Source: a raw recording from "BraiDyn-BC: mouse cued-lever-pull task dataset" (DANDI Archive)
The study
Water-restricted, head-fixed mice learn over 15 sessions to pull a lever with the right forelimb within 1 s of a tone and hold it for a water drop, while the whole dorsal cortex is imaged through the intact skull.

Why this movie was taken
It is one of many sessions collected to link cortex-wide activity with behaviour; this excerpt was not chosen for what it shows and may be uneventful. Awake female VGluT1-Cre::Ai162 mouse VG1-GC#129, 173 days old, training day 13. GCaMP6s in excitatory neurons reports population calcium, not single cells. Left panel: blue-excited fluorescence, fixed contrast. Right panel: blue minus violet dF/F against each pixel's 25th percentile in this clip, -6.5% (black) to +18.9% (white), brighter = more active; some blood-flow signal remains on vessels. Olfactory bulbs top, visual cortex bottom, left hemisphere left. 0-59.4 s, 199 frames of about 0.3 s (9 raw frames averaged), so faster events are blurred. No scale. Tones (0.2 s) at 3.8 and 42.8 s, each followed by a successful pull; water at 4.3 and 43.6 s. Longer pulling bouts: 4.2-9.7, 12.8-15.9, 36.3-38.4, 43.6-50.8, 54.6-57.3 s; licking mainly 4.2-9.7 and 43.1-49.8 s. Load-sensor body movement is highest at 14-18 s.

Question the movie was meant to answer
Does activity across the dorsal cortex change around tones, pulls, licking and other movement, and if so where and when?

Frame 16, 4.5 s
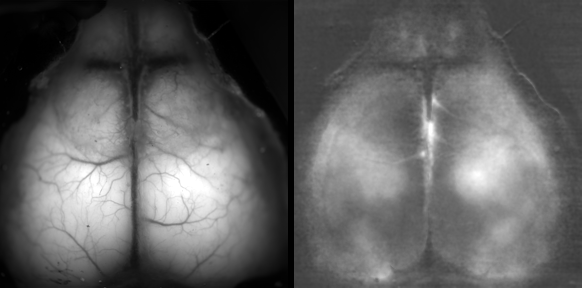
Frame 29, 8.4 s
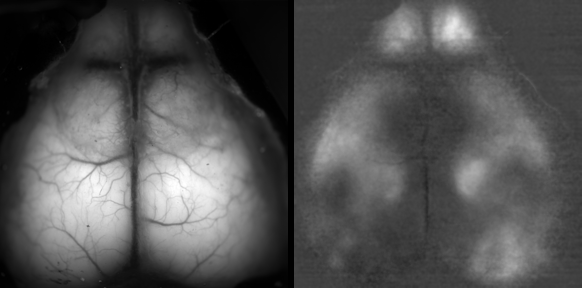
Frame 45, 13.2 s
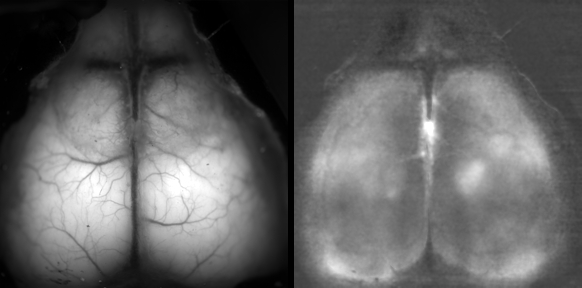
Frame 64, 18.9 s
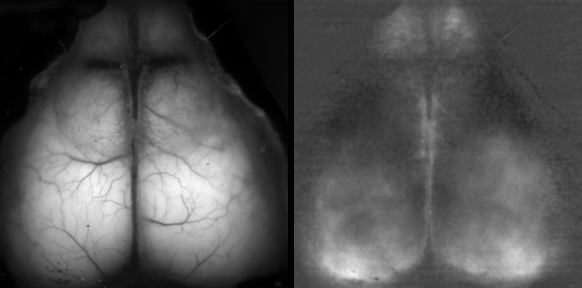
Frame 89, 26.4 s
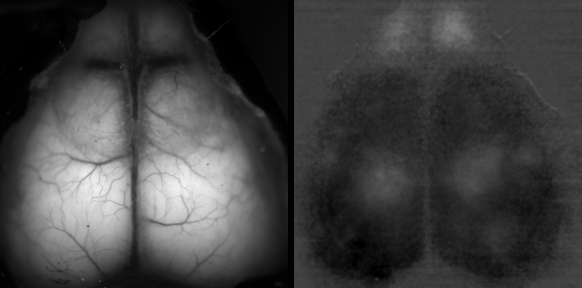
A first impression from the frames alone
A midline-active, limb-low state recurs before cued and uncued pulls. Seen: limb areas are low while midline cortex is raised around 1.5-3.0, 24.9, 27.9, 32.1-32.7, 36.0 and 42.3 s, and a logged pull follows each within about 2 s. The state precedes both tones, so the tone does not cause it. Known: in other mice, motor cortex is inhibited and movement declines before self-initiated pulls (PMC9671502). Inference: it may be preparation, or simply stillness that must come before any new movement. If the task required a quiet lever before the tone, the pre-tone cases would follow from the design. Some flares coincide with slight brain shifts.

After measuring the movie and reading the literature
Midline cortex brightens, limb cortex dims, before pulls
In the pauses between lever pulls, limb-sensing cortex goes quiet while a strip along the brain's midline rises; nearly every such episode ends in a pull, but so does every pause, fewer than half of unprompted pulls have it, and any extra forewarning it gives is weak and untested against body video.

What could not be tested comes first. Whether this pattern forecasts a pull better than equal stillness needs body and pupil video, which these excerpts lack. Elapsed pause time was the best substitute, and there the results are mixed.

The pattern itself is real. Medial frontal and retrosplenial cortex rise while limb cortex is low at every moment listed (at 42.3 s: +5.7, +7.0 and -5.1%). It occurs in 6 of 6 movies from four mice, though the opposed map is not the second principal component in every movie. Of 45 blindly detected episodes, 43 had a pull during them or within 1.2 s after; in the main clip 6 of 6, with 3.6 expected by shifting.

The converse is weaker. Only 28 of 68 uncued pulls, 5 of 12 in this clip, had the pattern in the preceding 1.5 s. A pull within 2 s follows 76% of state frames here and 70% of other free frames. The state grows with time since the last pull in all six movies, as expected if pull- and lick-driven limb activity subsides. The tone cases follow from the task: a pull in the waiting interval extends it by 3-4 s. I therefore read it mainly as the cortical pattern of a pause.

Does it add anything? Pooled over 63 uncued pauses, high midline and low limb signal forecast a pull 0.45-1.35 s ahead beyond elapsed time (gap-swap p=0.014 and 0.016). But the main clip alone is not significant (p=0.11 and 0.41), the midline term falls to p=0.098 without this mouse, and to 0.068 with cued pauses included. Simple matching was null at two of three leads. The models were chosen after looking.

Could processing make it? The 25th-percentile baseline is fixed per pixel, so it offsets levels but cannot time events; zero is thus arbitrary. Averaging nine raw frames (0.3 s) could leak movement into the last frame before a pull, but a 0.75 s gap leaves the effect. Residual shifts correlate with the index (r=0.71), yet including them does not remove the term. Simplified blood-flow correction cannot be fully excluded. One-minute excerpts cut off long pauses, and the excerpts available were all dense with pulls, which inflates 'a pull follows'.

The nearest paper opened, PMC9671502, already reports motor inhibition and reduced movement before self-initiated pulls. What is left is the midline rise. Abstract-only preprints on a resting mode predicting cued pulls may cover it. Seen: the pattern and its timing. Untested: preparation, suppression, arousal, cause.

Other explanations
A. Elapsed-time/stillness state with no extra information. For: base rates, 2 of 3 risk-set leads null, main clip not significant. Against: pooled gap-swap p=0.014-0.020. About 60%.
B. Unlogged movement or arousal before the pull. For: in the source paper's example session forepaws and nose move before onset and retrosplenial and visual traces follow pupil dilation; visual flares and small vertical shifts accompany some episodes. Against: limb signal is low, and the visual covariate does not remove the midline term. About 20%; needs video.
C. Motor preparation with limb suppression. For: midline up and limb down ahead of uncued pulls. Against: absent before 40 of 68 uncued pulls by the fixed threshold. About 20%.
D. Motion, blood flow, baseline or averaging as the whole pattern. For: vertical shift correlates with the index in this clip and others (r=0.71, 0.64, 0.63, 0.52, 0.22, -0.39). Against: sub-0.3 px shifts, area-shaped bilateral map, recurrence across mice, and the midline term stays with shift as covariate. Under 7%.
E. Tone-caused: rejected, since 5 of 12 uncued pulls here follow the state and it is present before the 42.8 s tone.

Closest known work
Nearest opened: PMC9671502 (Mitelut 2022; passages). Same: self-initiated lever pulls under wide-field calcium imaging; motor cortex inhibition from about 5 s before pulls, less body movement before pulls, limb cortex generally most informative, oscillations from repeated recent pulls handled by a lockout. Left as new: the accompanying midline rise, not described in the passages read.
PMC13738511 and PMC13746218 (preprints; opened, abstract only): phase of a resting rotational mode at cue arrival predicts lever pulling in mice. Close in claim; no areas given; cued pulls. Whether it uses this dataset is unverified, and its full text could remove what is left as new.
PMC10120783 (opened, passages): anterior M2 activation rises in the 3 s before spontaneous locomotion; different movement.
PMC12871110 (opened, passages): retrosplenial and other motifs, and cortex-behaviour correlation in the second before spontaneous forepaw movement; different mice, no lever.
PMC10592480 (opened, passages): frontal variance falls more than 2 s before locomotion; different measure.
PMC7096182 (opened, passages): medial and somatomotor subnetworks around sharp-wave ripples; different state.
PMC8285666 (abstract only): orofacial suppression with frontal excitation during delayed licking; cued.

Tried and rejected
Counting 'pull within 2 s': near base rate. Risk-set matching on elapsed time, index: +0.21 z p=0.17, +0.48 p=0.005, +0.25 p=0.21 at 0.6, 0.9, 1.2 s; main clip -0.14 (n=5), -0.26 (n=2), -0.45 (n=2). Single regions: medial frontal p=0.017 at 0.6 s, 0.078 at 0.9 s; retrosplenial, limb, visual and olfactory bulb not significant at either lead. Matching on 2 s load-sensor bins: +0.45 z, p=0.014, n=19; bins too coarse to trust. Within limb-low frames, pulls within 1 s are commoner when the midline is high in 6 of 6 movies, but this does not control elapsed time, and within 2 s rec_16131126 reverses (0.86 vs 0.91). Dropping each mouse and main-only tests weakened the claim. About 30 comparisons, uncorrected. Literature searches for a default-mode or quiet-state match found nothing closer.

